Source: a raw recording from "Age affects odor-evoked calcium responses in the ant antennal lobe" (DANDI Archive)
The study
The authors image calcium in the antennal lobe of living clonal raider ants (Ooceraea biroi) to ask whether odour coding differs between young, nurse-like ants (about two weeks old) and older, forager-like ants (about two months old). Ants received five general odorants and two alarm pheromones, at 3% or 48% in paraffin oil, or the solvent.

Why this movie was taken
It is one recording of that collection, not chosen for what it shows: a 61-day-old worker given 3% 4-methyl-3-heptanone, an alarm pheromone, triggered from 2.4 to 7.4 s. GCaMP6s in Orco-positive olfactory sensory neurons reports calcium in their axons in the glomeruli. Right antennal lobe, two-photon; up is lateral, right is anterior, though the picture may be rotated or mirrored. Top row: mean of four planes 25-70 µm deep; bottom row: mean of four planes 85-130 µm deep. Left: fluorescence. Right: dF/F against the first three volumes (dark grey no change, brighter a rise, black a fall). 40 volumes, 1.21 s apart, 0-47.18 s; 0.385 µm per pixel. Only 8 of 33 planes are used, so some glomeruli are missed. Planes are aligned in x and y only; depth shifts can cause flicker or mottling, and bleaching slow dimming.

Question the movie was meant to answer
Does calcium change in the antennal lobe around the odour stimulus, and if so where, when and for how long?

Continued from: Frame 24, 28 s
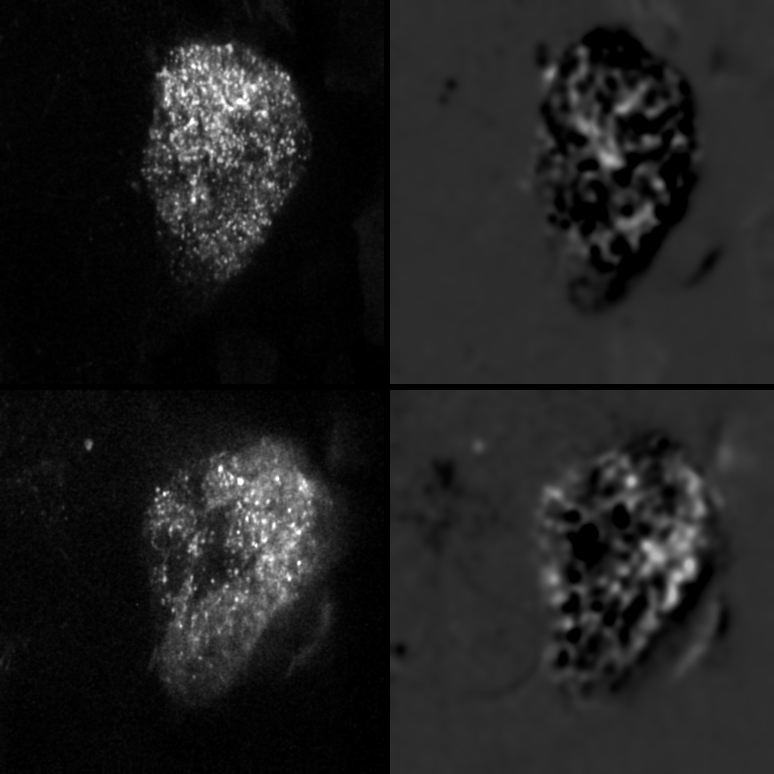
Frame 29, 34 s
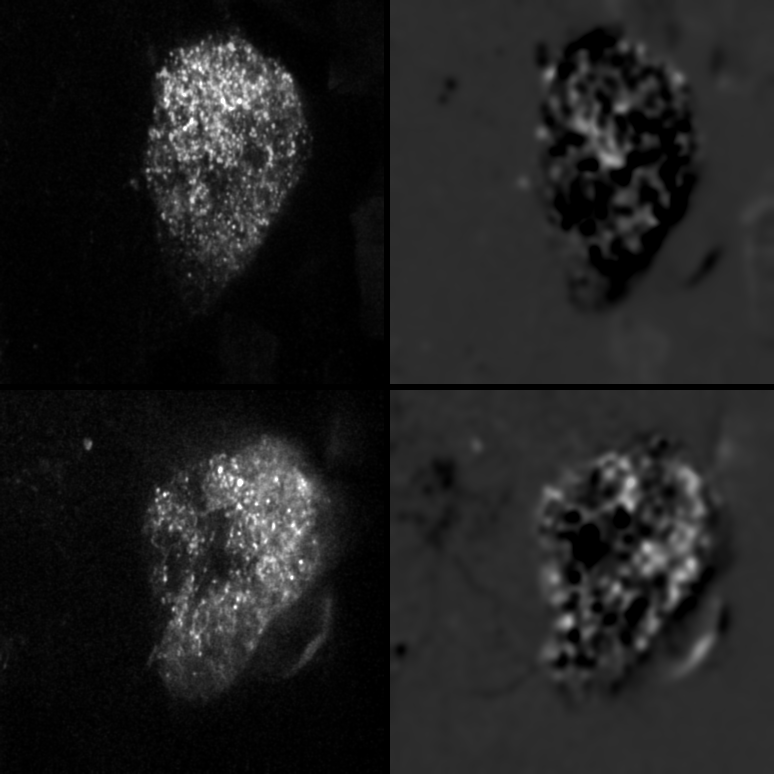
The deep lobe has largely held its new position, rocking less than before, and by 33.9 s, 26.5 s after the pheromone ended, its sensory axons show a standing pattern rather than a clear decaying response. The fall over the puncta at the core's posterior border and the anterior rises persist in every volume. The patch beside the core holds near 60% to 31 s and eases to about 47% by 33.9 s, still over the ring-like glomerular outline. Duration alone does not rule out odour input, since responses to a strong dose of 3-hexanone in another ant outlasted 30 s. The patch's earlier swings with position make a lasting depth offset more likely; ongoing firing remains possible, but nothing ties it to the odour.

The remaining changes still follow position. The outside strand is brightest at 30 s and thin again at 31 s, while a small ring of rises at the top of the deep lobe is clear at 29, 33 and 34 s but broken up between. From 31 s a separate, elongated rise also stands out at the core's lateral border, over bright puncta.

Superficially, the falls ease at 33 s and return within one volume, and the central rise weakens and recovers with them. Such rapid joint reversal argues against inhibition and against slow calcium accumulation there.

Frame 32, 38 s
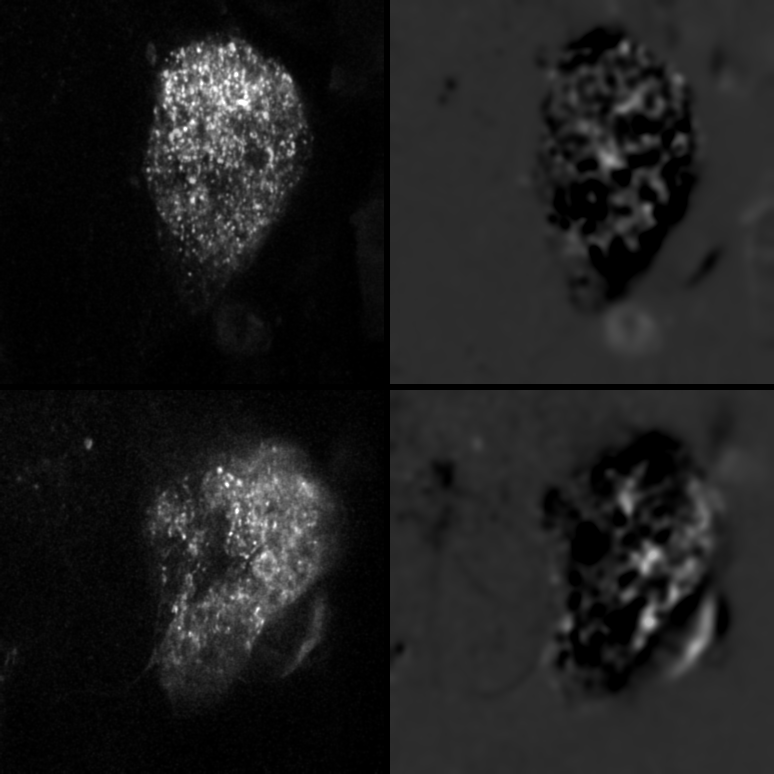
The deep lobe holds nearly still to 35.1 s, starts to slide at 36.3 s and swings by 37.5 s, about 30 s after the pheromone ended, so its sensory axons again show position changes rather than late input. The outside strand brightens first, as falls spread from the lobe's top. By 37.5 s falls cover the top, posterior edge and narrow end. The long curved fibre is not back in focus and the puncta do not match those at 8.5 or 15.7 s, so the lobe has reached a different position. Inhibition sweeping so much of the lobe within one volume is unlikely.

The patch beside the core stays between about 50% and 60%. The small ring of labelled axons beneath it, about 10 µm across, is sharpest at 37.5 s, and the patch covers its lateral rim. This is probably a glomerular outline, in which case the rise may largely reflect a displaced glomerulus; ongoing firing is not excluded.

In the superficial planes, a faint round profile sharpens beyond the narrow end while the spot beyond the posterior margin fades. The profile lies outside the neuropil, so it is probably other tissue entering focus, and both depths have moved.

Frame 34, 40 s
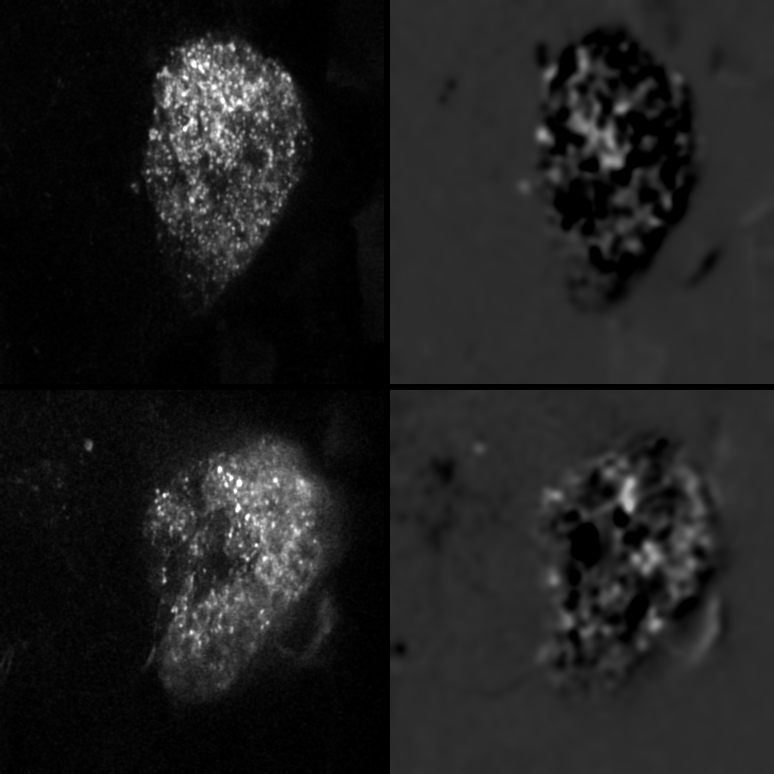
The lobe is rocking back, 32.5 s after the pheromone ended, and its sensory axons recover too fast and over too wide an area for inhibition. In the deep planes, the falls at the top, posterior edge and narrow end mostly ease within one volume, by 38.7 s, and small rises appear at the upper posterior edge by 39.9 s. The outside strand is still bright at 38.7 s and then dims.

The patch beside the core weakens from about 56% to 43% as the ring beneath it becomes less distinct, so the two still go together and the ring's focus could explain much of the patch. A lasting depth offset or ongoing firing could each sustain it. The elongated rise at the core's lateral border strengthens at the same time, over bright puncta, and is now as strong as the patch; it arose far too late to be linked to the pulse.

Superficially, the round profile beyond the narrow end fades first. By 39.9 s the spot beyond the posterior margin returns as the central rise strengthens, again fitting movement.

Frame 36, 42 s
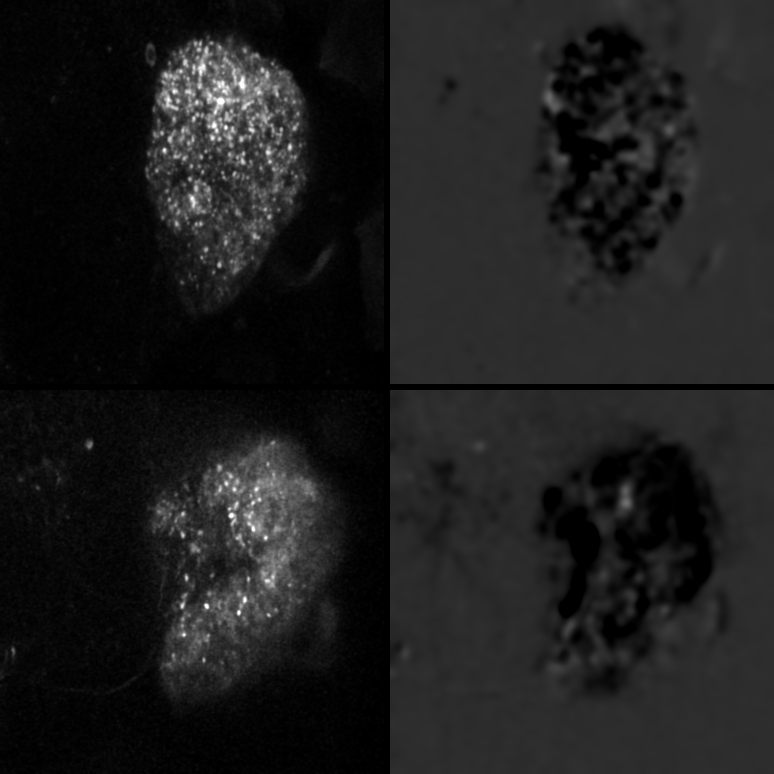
The deep lobe holds its position to 41.1 s, then swings sharply by 42.3 s, about 35 s after the pheromone ended, and its sensory axons again show displacement rather than input. In one volume, falls replace the rises at the top and anterior margin, the fall at the core's posterior border extends along the posterior edge and the long curved fibre returns. Unlike at 38 s, the outside strand dims. The puncta now resemble those at 1.2 s, before the odour.

The patch beside the core disappears, from about 40% to slightly below baseline within that volume. The ring beneath it goes too, and the compact clump of terminals seen at 1.2, 8.5 and 15.7 s takes its place. Losing the patch and the ring together with the position is strong evidence that displaced terminals made much of the rise. The compact rise that survives is the separate one at the core's lateral border, about 20 µm away, beside a round group of puncta that has entered focus and looks like another glomerulus.

Superficially, the outside strand returns from 41.1 s and the central rise weakens, then becomes a fall. A round cluster of axonal puncta toward the narrow end looks like a glomerulus, but it has no matching dF/F rise, so it is better read as anatomy in focus than as activity.

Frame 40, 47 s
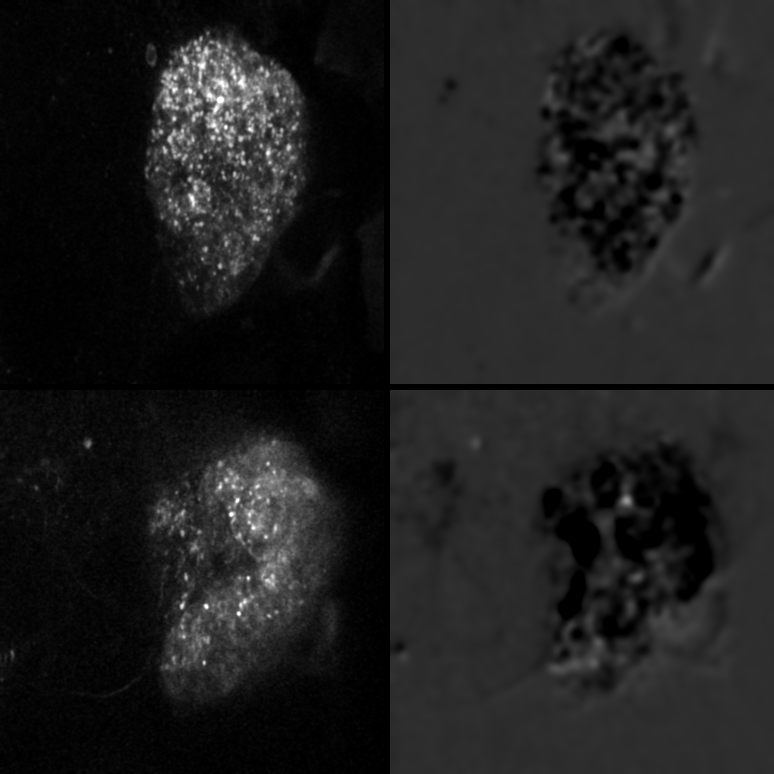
The recording ends 39.8 s after the pheromone stopped, without a glomerular calcium rise in the sensory axons that can be tied to the odour. Superficially, the falls ease sharply by 43.6 s. At 44.8 s the lobe comes closer to its resting arrangement than at any time since about 19 s: the change at the outside strand nearly vanishes and only a weak central rise shows. By 46 s that rise breaks up and the strand regains its paired dark and bright edges. This again fits displacement better than inhibition or new input.

The deep lobe rocks less and the long curved fibre stays in focus. Its puncta resemble those at 1.2 s, yet the lobe is about 15% dimmer than it was then, so bleaching probably adds to a residual depth offset. The site of the patch beside the core stays at or just below baseline. The compact rise at the core's lateral border persists, and weak rises build at the narrow end, both too late to link to the pulse.

A response to this low dose may still have been missed, either beneath the movement or in glomeruli outside the eight planes, so this is not evidence that these neurons ignore 4-methyl-3-heptanone.

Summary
Odorants opening Orco-containing receptors in antennal sensory neurons should send calcium into their axon terminals in particular glomeruli, so GCaMP6s here reports input to the lobe. Before the pheromone, these axons showed only fine mottling (0 s) and a mild disturbance at 1.2 s. From 4.8 s, during the pulse, the lobe shifted and then rocked between positions for the rest of the recording. Rises and falls reversed across wide areas within single volumes as puncta and fibres changed focus, notably at 8.5, 10, 15.7, 24, 37.5 and 42.3 s. The deep positions at 4.8, 8.5, 15.7 s and from 42 s resemble the one at 1.2 s, before the odour. The superficial lobe nearly settled around 12-14.5 and 18.2 s, without a strong glomerular rise. A deep patch beside the core appeared by 6 s, swung between about 5% and 60% with position, and vanished at 42.3 s. Bright puncta at the core's posterior border dimmed steadily to about half, through every swing; slow drift or bleaching explains this better than inhibition. By 47 s the long deep fibre was visible again, yet falls remained, probably from residual offset and some bleaching.

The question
Partly at best: fluorescence changes after odour onset, but this movie shows no calcium response that can be assigned to 4-methyl-3-heptanone. Rises at the deep lobe's top and posterior edge were already present at 2.4 s, as the trigger opened. The 4.8 s volume combines widespread changes with shifted anatomy, and 10 and 17 s show the deep pattern following position. The quieter superficial volumes argue against a strong, lasting response in those planes, but not against a brief one. The deep patch began during the pulse, but it dropped and recovered within single volumes and was lost together with the glomerular ring beneath it. Strong 3-hexanone responses in another ant instead rose within two volumes and faded smoothly over tens of seconds. A weak response, or one in unsampled glomeruli, remains possible. Where, when and for how long therefore stay unanswered.

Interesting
First, the largest early movement began during the pheromone. It could be an alarm-related motor reaction, but a similar position occurred at 1.2 s, an equally abrupt shift followed isopropanol in this ant, and a repeat of the pheromone produced none at onset. My confidence in a link is very low. Filming antennae and legs or recording muscle activity, across randomised solvent and odour trials, would test it.

Second, the deep patch could be a responding or tonically active glomerulus, or terminals moved into focus. Its ring-like outline came and went with position, which favours displacement. Against that, the clump of terminals there was roughly 25-40% brighter at 4.8, 8.5 and 15.7 s than at 1.2 s, and was back near that level after 42 s, in positions that match imperfectly. My confidence in displacement is moderate. A calcium-insensitive red marker and three-dimensional registration of all planes would separate them.

Third, a thin fibre curves away from the deep lobe (0, 47 s). It could be a labelled axon outside the glomeruli, perhaps from off-target expression, or an autofluorescent trachea. I am confident it exists, not what it is. Orco and GFP antibody staining, axon tracing and imaging of unlabelled ants would identify it.

